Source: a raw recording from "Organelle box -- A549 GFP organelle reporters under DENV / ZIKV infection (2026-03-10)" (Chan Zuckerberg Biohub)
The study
Live A549 human lung adenocarcinoma cells, each well carrying one GFP-tagged organelle marker (NPM1, H2BC21, ACTB, SLC3A2 or G3BP1), were imaged in 3D every 6 h on a spinning-disk confocal, in two uninfected wells, one Dengue-infected well and one Zika-infected well per marker.

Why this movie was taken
It is one of 31 uninfected control fields with the H2BC21 marker (this one from well A2), for comparison with 16 Dengue and 16 Zika fields. It was not selected for any event. Left panel: GFP-tagged H2BC21, marking chromatin, as a maximum projection that may not span the cells' whole depth. Right panel: label-free phase of the same field, one plane, reconstructed from brightfield. Scale 0.353 µm per pixel. There are only four frames, at 0, 6, 12 and 18 h after the first frame, so cells can move, divide or detach unseen between them. Fluorescence is reduced in size and shown at gamma 0.7 with fixed contrast; the brightest parts can saturate. Bleaching, drift and focus are not corrected. Fields of one well may overlap.

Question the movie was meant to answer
Without virus, what do the number, position, shape and chromatin appearance of the nuclei, and the cells seen in phase, look like over 18 h, as a baseline for the infected wells?

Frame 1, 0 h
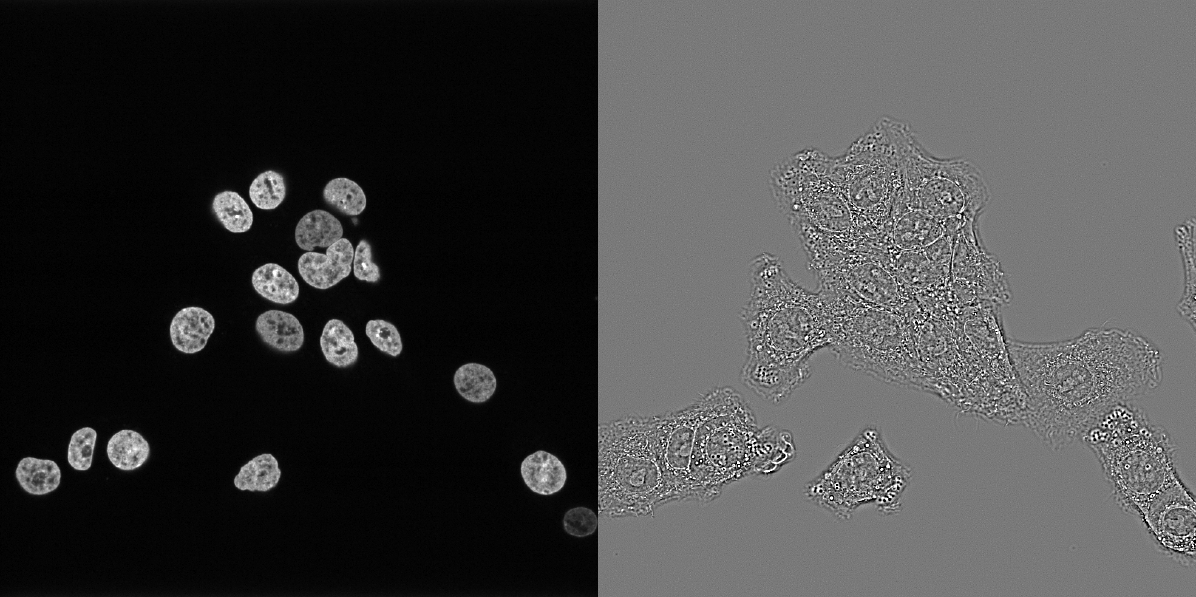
These A549 cells, an epithelial line from a lung adenocarcinoma, grow as flat, adherent islands and carry histone H2B (H2BC21) fused to GFP. H2B is built into nucleosomes, so the signal maps DNA packing: dense heterochromatin is bright, open chromatin dimmer, and nucleoli, where ribosomes are made, appear as dark holes because they hold little DNA. In a cycling cell this pattern should give way to compact chromosomes at mitosis, then re-form in two daughters. The uninfected field sets the baseline of division, movement, nuclear shape and spontaneous death against which Dengue and Zika effects can be judged.

At 0 h the population is in interphase: about 18 nuclei have smooth outlines, mottled chromatin and nucleolar holes, with no condensed chromosomes or pyknotic remnants. Most cells share one cohesive island, with smaller groups and a single cell on open substrate, so there is ample room to spread; thin ruffled margins suggest active edges. Nuclei vary as expected in an aneuploid cancer line: one is deeply lobed, or two overlapping in projection, and a faint speck beside another may be a micronucleus. The dimmer nuclei probably express less fusion protein or lie partly out of the imaged depth.

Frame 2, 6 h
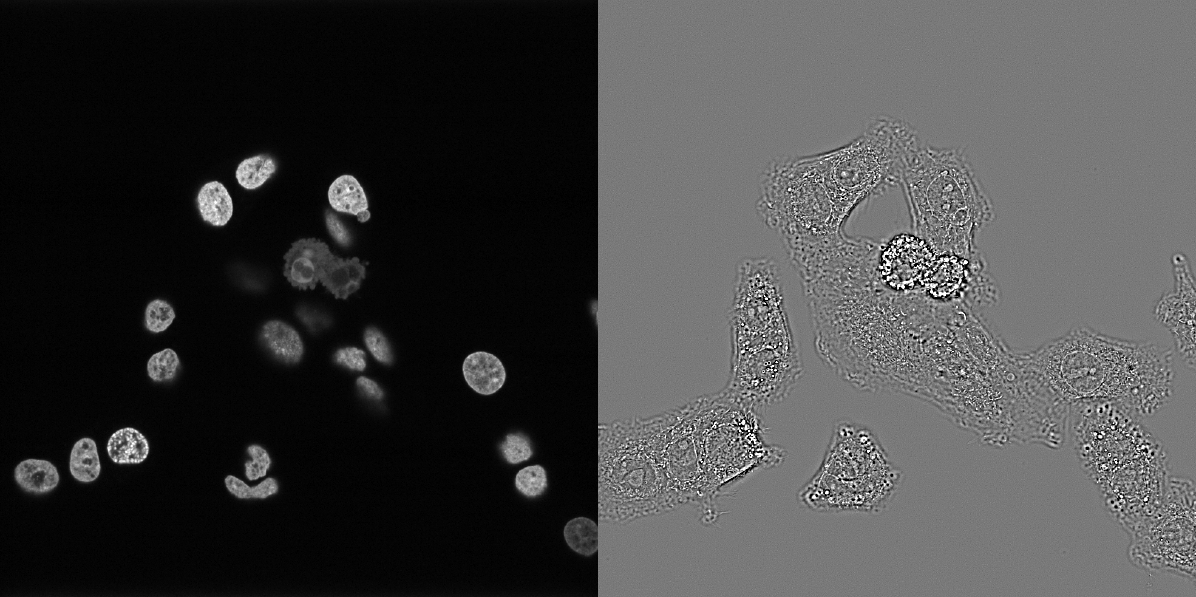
Over these 6 h the population both divides and loses cells. At the island's left edge one nucleus has been replaced by two smaller ones in an elongated pair that has pulled away from the island and now touches the group below. Another pair has replaced a nucleus in the lower-right group, so both mitoses probably finished unseen between frames; a third is likely within the island, where three small, blurred nuclei lie where two lay before. The isolated cell now has two irregular nuclear profiles inside one phase outline. A faint phase line runs between them, so they may be two daughters still pressed together; failed cytokinesis or one deeply lobed nucleus could look similar.

Inside the island, two adjoining cells have rounded up and blebbed where the lobed nucleus and its dim neighbour lay. Their H2B-GFP is faint and spread through the cell bodies around dark vacuole-like spaces, and one holds a bright-rimmed ring about 7 µm across, perhaps chromatin pushed to the edge of a shrunken nucleus. They are probably dying; newly dividing daughters would show compact chromatin. A gap has opened beside them, probably as they contracted and contacts gave way.

One lower-left nucleus has turned coarsely granular with a bright rim, possibly entering prophase, though early death or stress could look similar. The suspected micronucleus is larger and clearer, abutting a nucleus. Blurred island nuclei probably lie out of focus.

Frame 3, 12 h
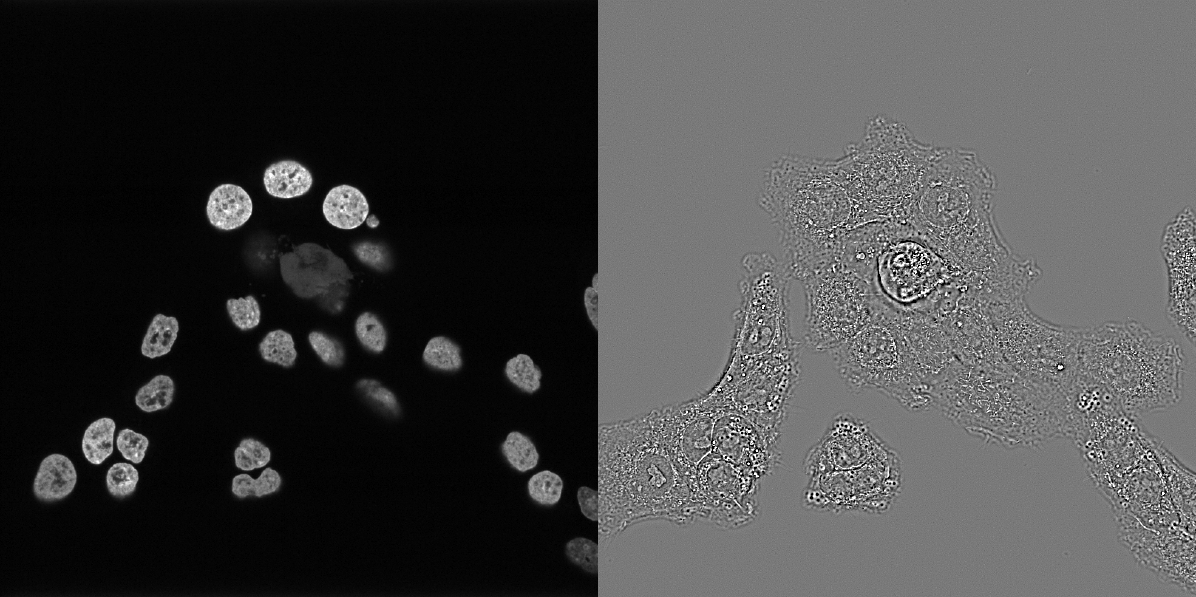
The uninfected population keeps dividing while its neighbours repair the island around the dying pair. The coarsely granular lower-left nucleus has been replaced by two smaller interphase nuclei side by side, which supports prophase over early death. The large round nucleus at the island's right has probably divided too, since two smaller ones now flank its old position. A similar replacement within the island is less certain, because out-of-focus nuclei could have moved into view.

The two blebbing cells have become a rounded remnant with H2B-GFP dim and nearly uniform, and no recognisable nucleus. Chromatin organisation is lost, consistent with late death, perhaps secondary necrosis. A very dim, blurred body beside it, in place since 6 h, is more likely a living neighbour's nucleus out of focus. Neighbouring cells have spread to close the gap, restoring the sheet. The three upper nuclei are larger and rounder, at about 210 to 230 µm² against 150 to 180 µm² at 6 h; their total H2B-GFP has risen as well, which favours cell-cycle growth over flattening alone.

The isolated group still has two nuclear bodies, one deeply indented. They carry nearly equal H2B-GFP and a phase line now crosses between them, favouring two apposed daughter cells, one with a lobed nucleus, over a single binucleate cell. The micronucleus still abuts its nucleus across a dimmer line, so it is probably separate, though a thin chromatin bridge cannot be excluded.

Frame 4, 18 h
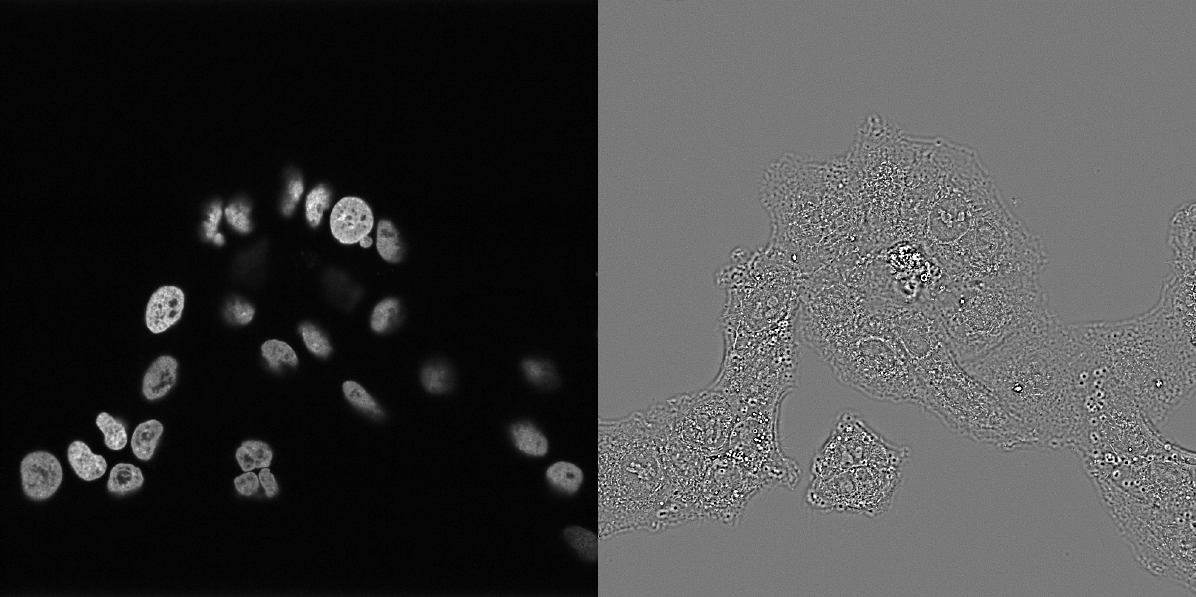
Division continues as the sheet reseals. Two of the large, round upper nuclei have each been replaced by a close pair of smaller ones, so their cells probably divided unseen, as their earlier growth in size and H2B-GFP would predict. The daughters look blurred and irregular, perhaps because they have not fully re-expanded or lie partly out of focus. A small lobe beside one could be mis-segregated chromatin. The third large nucleus, which had grown as much, remains undivided, its micronucleus persisting beside it. In the lower-left group two adjoining nuclei with similarly bright, fine-textured chromatin lie near where one bright nucleus was, suggesting another division, though less securely.

The dying remnant has collapsed into granular debris with almost no H2B-GFP left, roughly fifteen-fold dimmer than at 12 h. That is as expected if its chromatin is being degraded or lost, although debris lying outside the imaged depth would also dim. Two very faint, diffuse patches flank the debris rather than coincide with it, and are more likely out-of-focus nuclei of living cells. Living cells stay spread around it, and the left arm has rejoined the island.

The isolated group now shows three nuclear bodies, one on one side of the phase line and two on the other. The indented nucleus has apparently separated into two, or its lobes connect outside the imaged depth; whether a cell division was involved cannot be seen. This baseline therefore includes proliferation, death and abnormal nuclei without virus.

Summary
A549 cells grow as an adherent epithelial sheet, in which division adds cells and living neighbours cover places where cells die. H2B-GFP, built into nucleosomes, reports chromatin organisation. At 0 h about 18 interphase nuclei had mottled chromatin and dark nucleoli. By 6 h paired nuclei had replaced single ones at the island's left edge and lower right, while two adjoining island cells had rounded and blebbed, with H2B-GFP spread through their bodies. By 12 h a granular, possibly prophase nucleus and a large round one at the island's right had each given way to two smaller ones, and neighbours had closed the gap around the dying remnant. By 18 h two enlarged upper nuclei had been replaced by pairs, the remnant was granular debris almost empty of H2B-GFP, and the left arm had rejoined the island. About 26 nuclear bodies were then visible, plus two very dim patches that are probably nuclei out of focus. The divisions are inferred from these replacements; no metaphase or anaphase was captured.

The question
The movie answers partly. Nuclear bodies rose from about 18 to about 26 (0 and 18 h), though nuclei out of focus or at the field's edge make this approximate and it is not a cell count. Most nuclei stayed round to oval, with nucleolar holes and mottled chromatin, and they were smaller in probable new pairs. Positions shifted modestly as the groups spread and joined (6 to 18 h). The baseline also includes one focus of death (6 to 18 h), a probable micronucleus and an abnormal nuclear set. One field sampled every 6 h cannot give reliable rates, and blur limits chromatin texture and brightness comparisons, especially in the island at 6 and 18 h.

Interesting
1. The isolated cell goes from one nucleus (0 h) to two bodies (6 h) and three (18 h). At 12 h the two bodies hold nearly equal H2B-GFP and a phase line runs between them, so it may have become two tightly apposed daughters, one with a lobed nucleus. Failed cytokinesis, multipolar mitosis or a single lobed nucleus are not excluded. The change is clear, the cause uncertain. Imaging every 5 to 10 minutes with membrane and lamin markers would decide.

2. The dying pair becomes one rounded remnant enclosed by neighbours (12 h), then debris (18 h). Many epithelial cells can digest nearby apoptotic corpses (PMC11390485), so neighbours may be engulfing it, or it may lie on the sheet. Death is likely, engulfment a guess. Annexin V, a membrane-impermeant dye, caspase and acidification reporters, and 3D membrane imaging would separate these.

3. A probable micronucleus stays beside a large nucleus that remains undivided while two neighbours, which had grown to a similar size, divide. Mis-segregated DNA might delay the cycle, but one cell could differ by chance; confidence in a link is low. Lamin and γH2AX staining, p53/p21 reporters and tracking many micronucleated cells would test it.

